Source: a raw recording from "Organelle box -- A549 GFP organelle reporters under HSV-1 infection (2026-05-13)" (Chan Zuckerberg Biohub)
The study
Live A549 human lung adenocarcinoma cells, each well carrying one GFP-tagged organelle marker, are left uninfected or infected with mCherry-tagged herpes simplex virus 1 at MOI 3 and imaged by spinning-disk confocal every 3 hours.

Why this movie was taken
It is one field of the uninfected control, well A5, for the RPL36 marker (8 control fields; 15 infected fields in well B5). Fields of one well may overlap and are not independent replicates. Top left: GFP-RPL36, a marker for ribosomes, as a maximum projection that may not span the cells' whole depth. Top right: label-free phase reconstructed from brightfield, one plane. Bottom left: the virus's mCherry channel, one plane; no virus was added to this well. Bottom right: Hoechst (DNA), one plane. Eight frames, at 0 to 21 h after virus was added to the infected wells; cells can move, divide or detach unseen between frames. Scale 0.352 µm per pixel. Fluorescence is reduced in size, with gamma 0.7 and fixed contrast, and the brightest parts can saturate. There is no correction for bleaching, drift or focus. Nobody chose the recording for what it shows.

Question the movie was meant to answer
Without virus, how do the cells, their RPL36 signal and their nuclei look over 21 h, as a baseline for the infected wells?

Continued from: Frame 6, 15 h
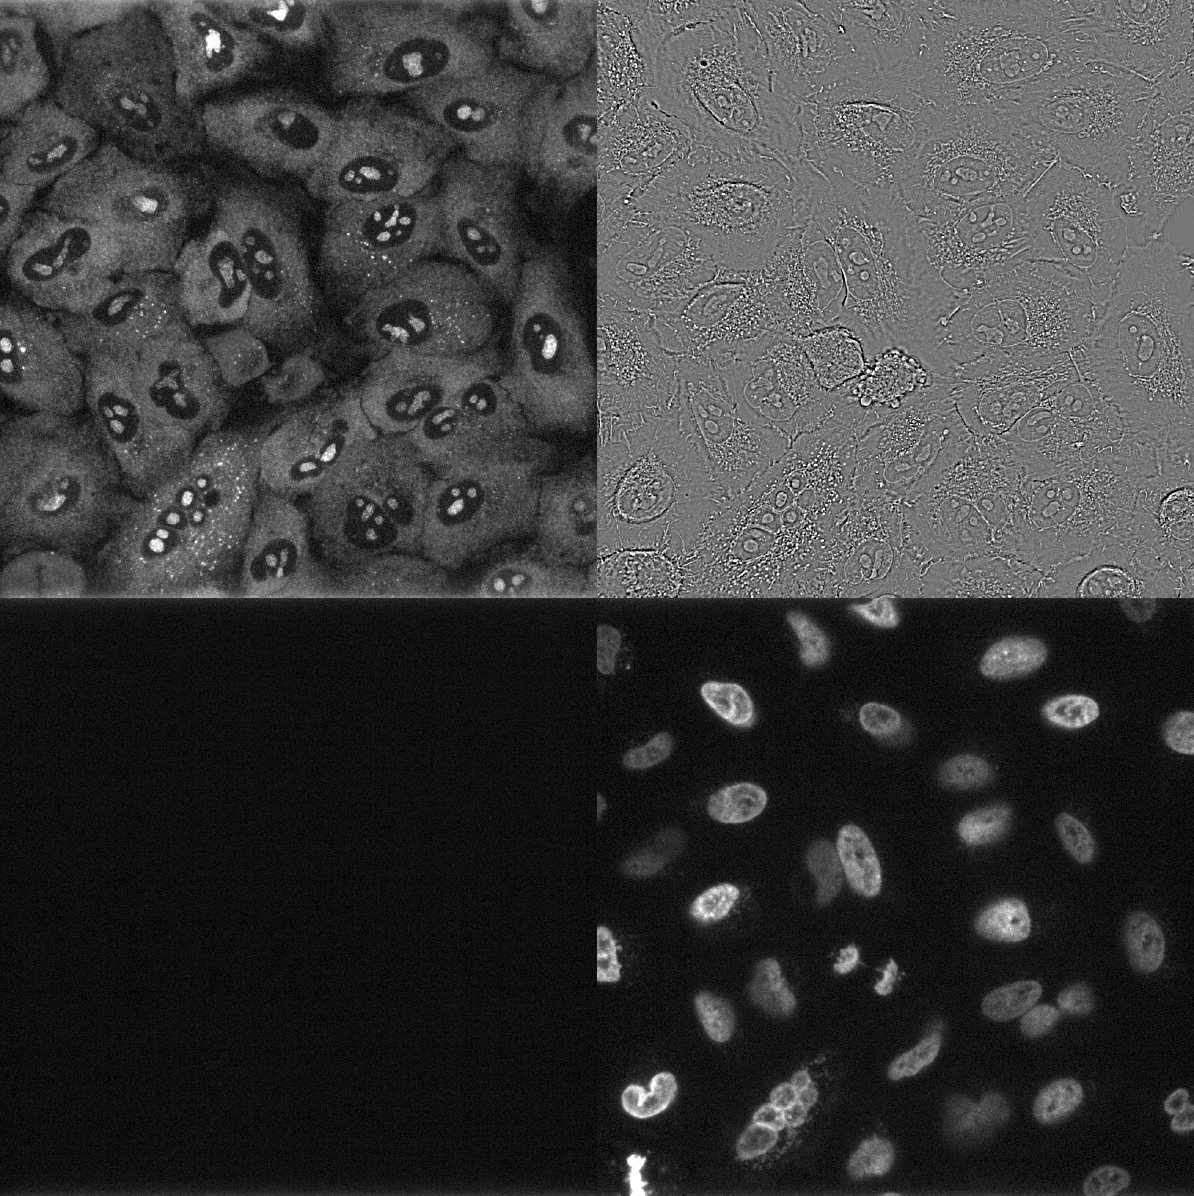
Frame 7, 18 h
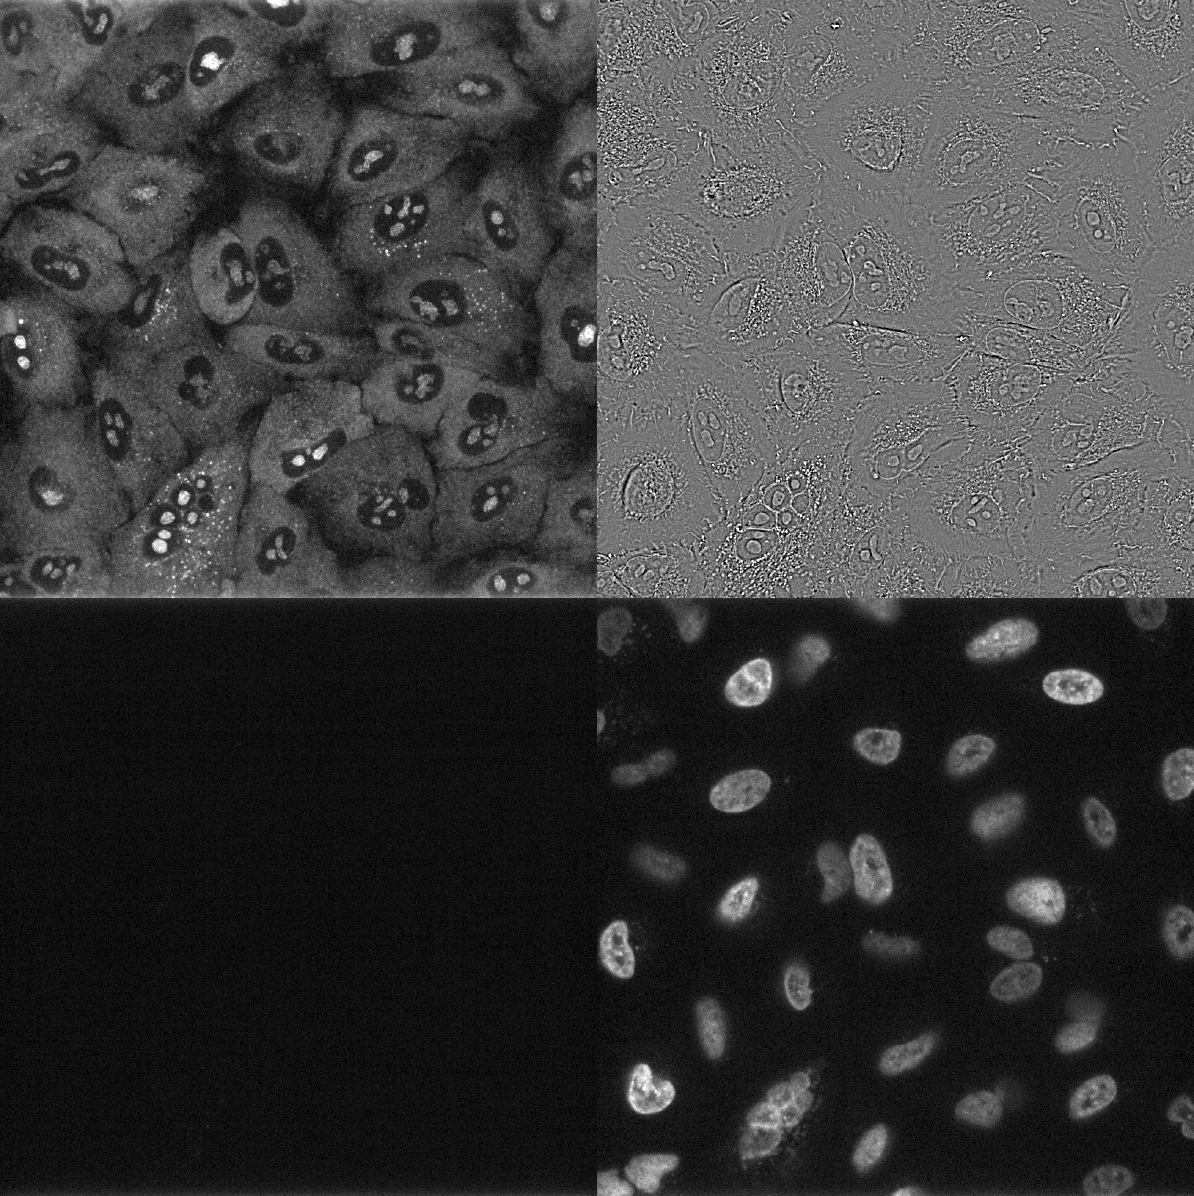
Both divisions seen at 15 h have probably finished, and the cells have returned to making ribosomes. The contracted pair in mid-sheet has been replaced by flat cells, and its likely daughters are now separated, each with an elongated nucleus, modest RPL36 nucleoli and dark nucleoplasm. No Hoechst thread joins them. The suspected chromatin bridge probably resolved or broke, though it could lie out of focus. Flattening and nucleolar reassembly further weaken apoptosis as an explanation. At the lower left, two neighbouring nuclei replace the metaphase plate, and the fully visible one contains several nucleolar pieces, as in earlier daughters.

The dumbbell nucleus again looks continuous in RPL36, with one lobe dim in the Hoechst plane, which favours a connected nucleus.

The multilobed cell and a few others keep their clusters of RPL36 granules. Some clusters lie in regions with Hoechst specks, but individual granules and specks rarely coincide, partly perhaps because RPL36 is projected through depth and Hoechst is one plane. The granules could be lysosomes with degraded ribosomes, autofluorescent material or protein aggregates, and they arise without detectable virus. No clear mitotic figure is visible, and mCherry remains empty.

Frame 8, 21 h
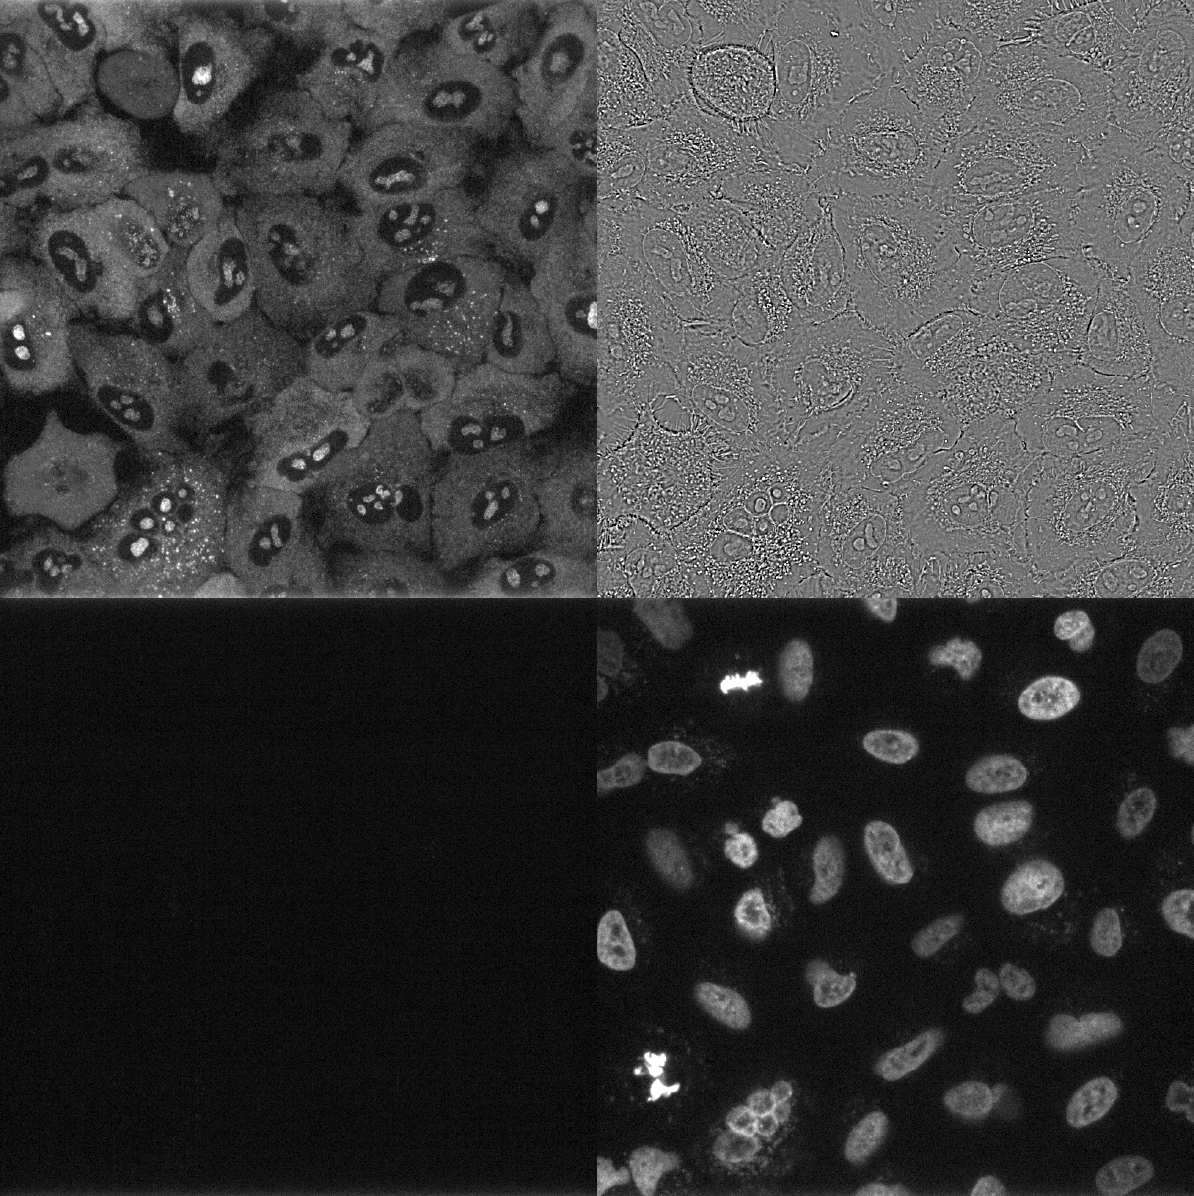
Mitosis continues to the end of the baseline. At the upper left, a cell with a bright nucleus at 18 h has rounded onto retraction fibres with a metaphase plate, and RPL36 fills it evenly. At the lower left, the cell with the notched nucleus has contracted but remains angular. Its chromosomes lie in scattered bright clumps and its nucleoli are gone, probably prometaphase, though a multipolar spindle or dying cell is possible.

Two divisions have probably just ended. In the left of the sheet, one oval nucleus with weak nucleoli has been replaced by two small nuclei with fragmented nucleoli, each with a small adjoining Hoechst body, perhaps a lobe or a micronucleus from missegregated chromatin. To the right of centre, above the dumbbell cell, another oval nucleus has become two small ones, one of them two-lobed, in adjoining cells whose nucleoli are barely formed. Both pairs are probably early-G1 daughters.

The oval, notched and upper-left nuclei already had unusually bright nucleoplasm at 15 h, about 0.6 of the nearby cytoplasm against a typical 0.36. Loss of contrast can therefore precede division by hours, perhaps partly because a thickening cell adds cytoplasm over its nucleus in the projection. The second pair's parent looked ordinary at 18 h, so the sign is not required.

The dumbbell's lobes now join in Hoechst, supporting one nucleus. The multilobed cell persists with its granules. With mCherry empty, transient nucleolar loss, irregular nuclei and RPL36 granules all belong to the baseline.

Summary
Uninfected A549 cells kept building ribosomes, interrupting nucleolar organisation mainly when they divided. In interphase, RPL36 marked nucleoli, where large subunits are assembled, and a cytoplasm probably filled mostly by mature ribosomes. The nucleoplasm between was dark. Mitotic cells showed condensed chromosomes, no nucleoli and smoothly spread RPL36 (3, 6, 12, 15 and 21 h). This fits other work in which Cdk1 silences rRNA synthesis and most nucleolar proteins disperse once the nuclear envelope opens [PMC4449194]. Likely daughters mostly regained nucleoli and dark nucleoplasm by the next frame, often as many small pieces. Between 9 and 12 h one presumed pair's pieces became fewer and larger, consistent with fusion. A mid-sheet pair was caught near the end of division at 15 h and had flattened by 18 h. Other divisions fell between frames and show only as new pairs of small nuclei (6 and 21 h).

An open sheet, with about 43% of the field free of cells at 0 h, became nearly continuous by 15 h (about 8% free) through spreading, migration and division. Roughly 20 nuclear bodies in view became about 40, partly because cells entered the field. RPL36 granules increased clearly in the multilobed cell, most of all between 12 and 15 h. A few other cells carried granules, but granules outside the multilobed cell did not become more frequent.

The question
The movie answers the question clearly for appearance in this field, but only partly as a quantitative baseline. Most cells stayed attached, with nucleoli, dark nucleoplasm and filled cytoplasm (compare 0, 12 and 21 h), while mCherry stayed empty. A second control field closed its gaps in the same way. Nucleolar loss with condensed chromosomes is normal mitosis (6, 15 and 21 h). Lobed or indented nuclei, weak nucleoli and RPL36 granules also occur without detectable virus, so none alone shows infection. In one infected field viewed for comparison, mCherry was bright by 15 h, the cell layer opened instead of closing, and many cells held clustered nuclei with RPL36 nucleoli lost or shrunken outside mitosis. That combination did not occur here.

Cytoplasmic RPL36 fell by roughly a tenth over 21 h in both control fields, but bleaching, focus, cell thinning and real loss cannot be separated. One field with 3 h gaps cannot give rates of division or death, and one infected field is an illustration, not a measured comparison.

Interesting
1. The multilobed cell stays undivided from 3 to 21 h, with nucleoli in most lobes and more RPL36 granules from 15 h than before. It may be a polyploid or senescent product of failed mitosis that is degrading ribosomes. The persistence is clear, the cause speculative. DNA content, p21, EdU and LysoTracker or LAMP1 staining, with and without autophagy inhibition, would test this. Untagged cells would control for autofluorescence.

2. Chromosome segregation may often be imperfect. The evidence is a possible chromatin bridge at 15 h, scattered chromosome clumps at 21 h, and small Hoechst bodies beside both daughters of one presumed pair at 21 h. My confidence is low to moderate, given single-plane Hoechst. H2B imaging in z-stacks every few minutes, with and without Hoechst or laser exposure, would separate inherent instability from imaging damage.

3. Some nuclei lose RPL36 contrast hours before dividing. At 15 h three interphase nuclei had nucleoplasm at about 0.6 of the nearby cytoplasm, against a typical 0.36, and all three had divided or entered mitosis by 21 h. The sign is neither specific nor required. The dumbbell nucleus was equally bright inside at 9 h and ordinary at 12 h without dividing, the 9 h neighbour recovered its contrast before dividing by 15 h, and one cell that divided after 18 h looked ordinary at 18 h. Late G2, reversible nucleolar stress, or a contracting cell with more cytoplasm over its nucleus in the projection could each explain it. My confidence is moderate for the change and low for its cause. Z-stacks, a cell-cycle reporter and 5-ethynyluridine labelling of new rRNA would distinguish them.

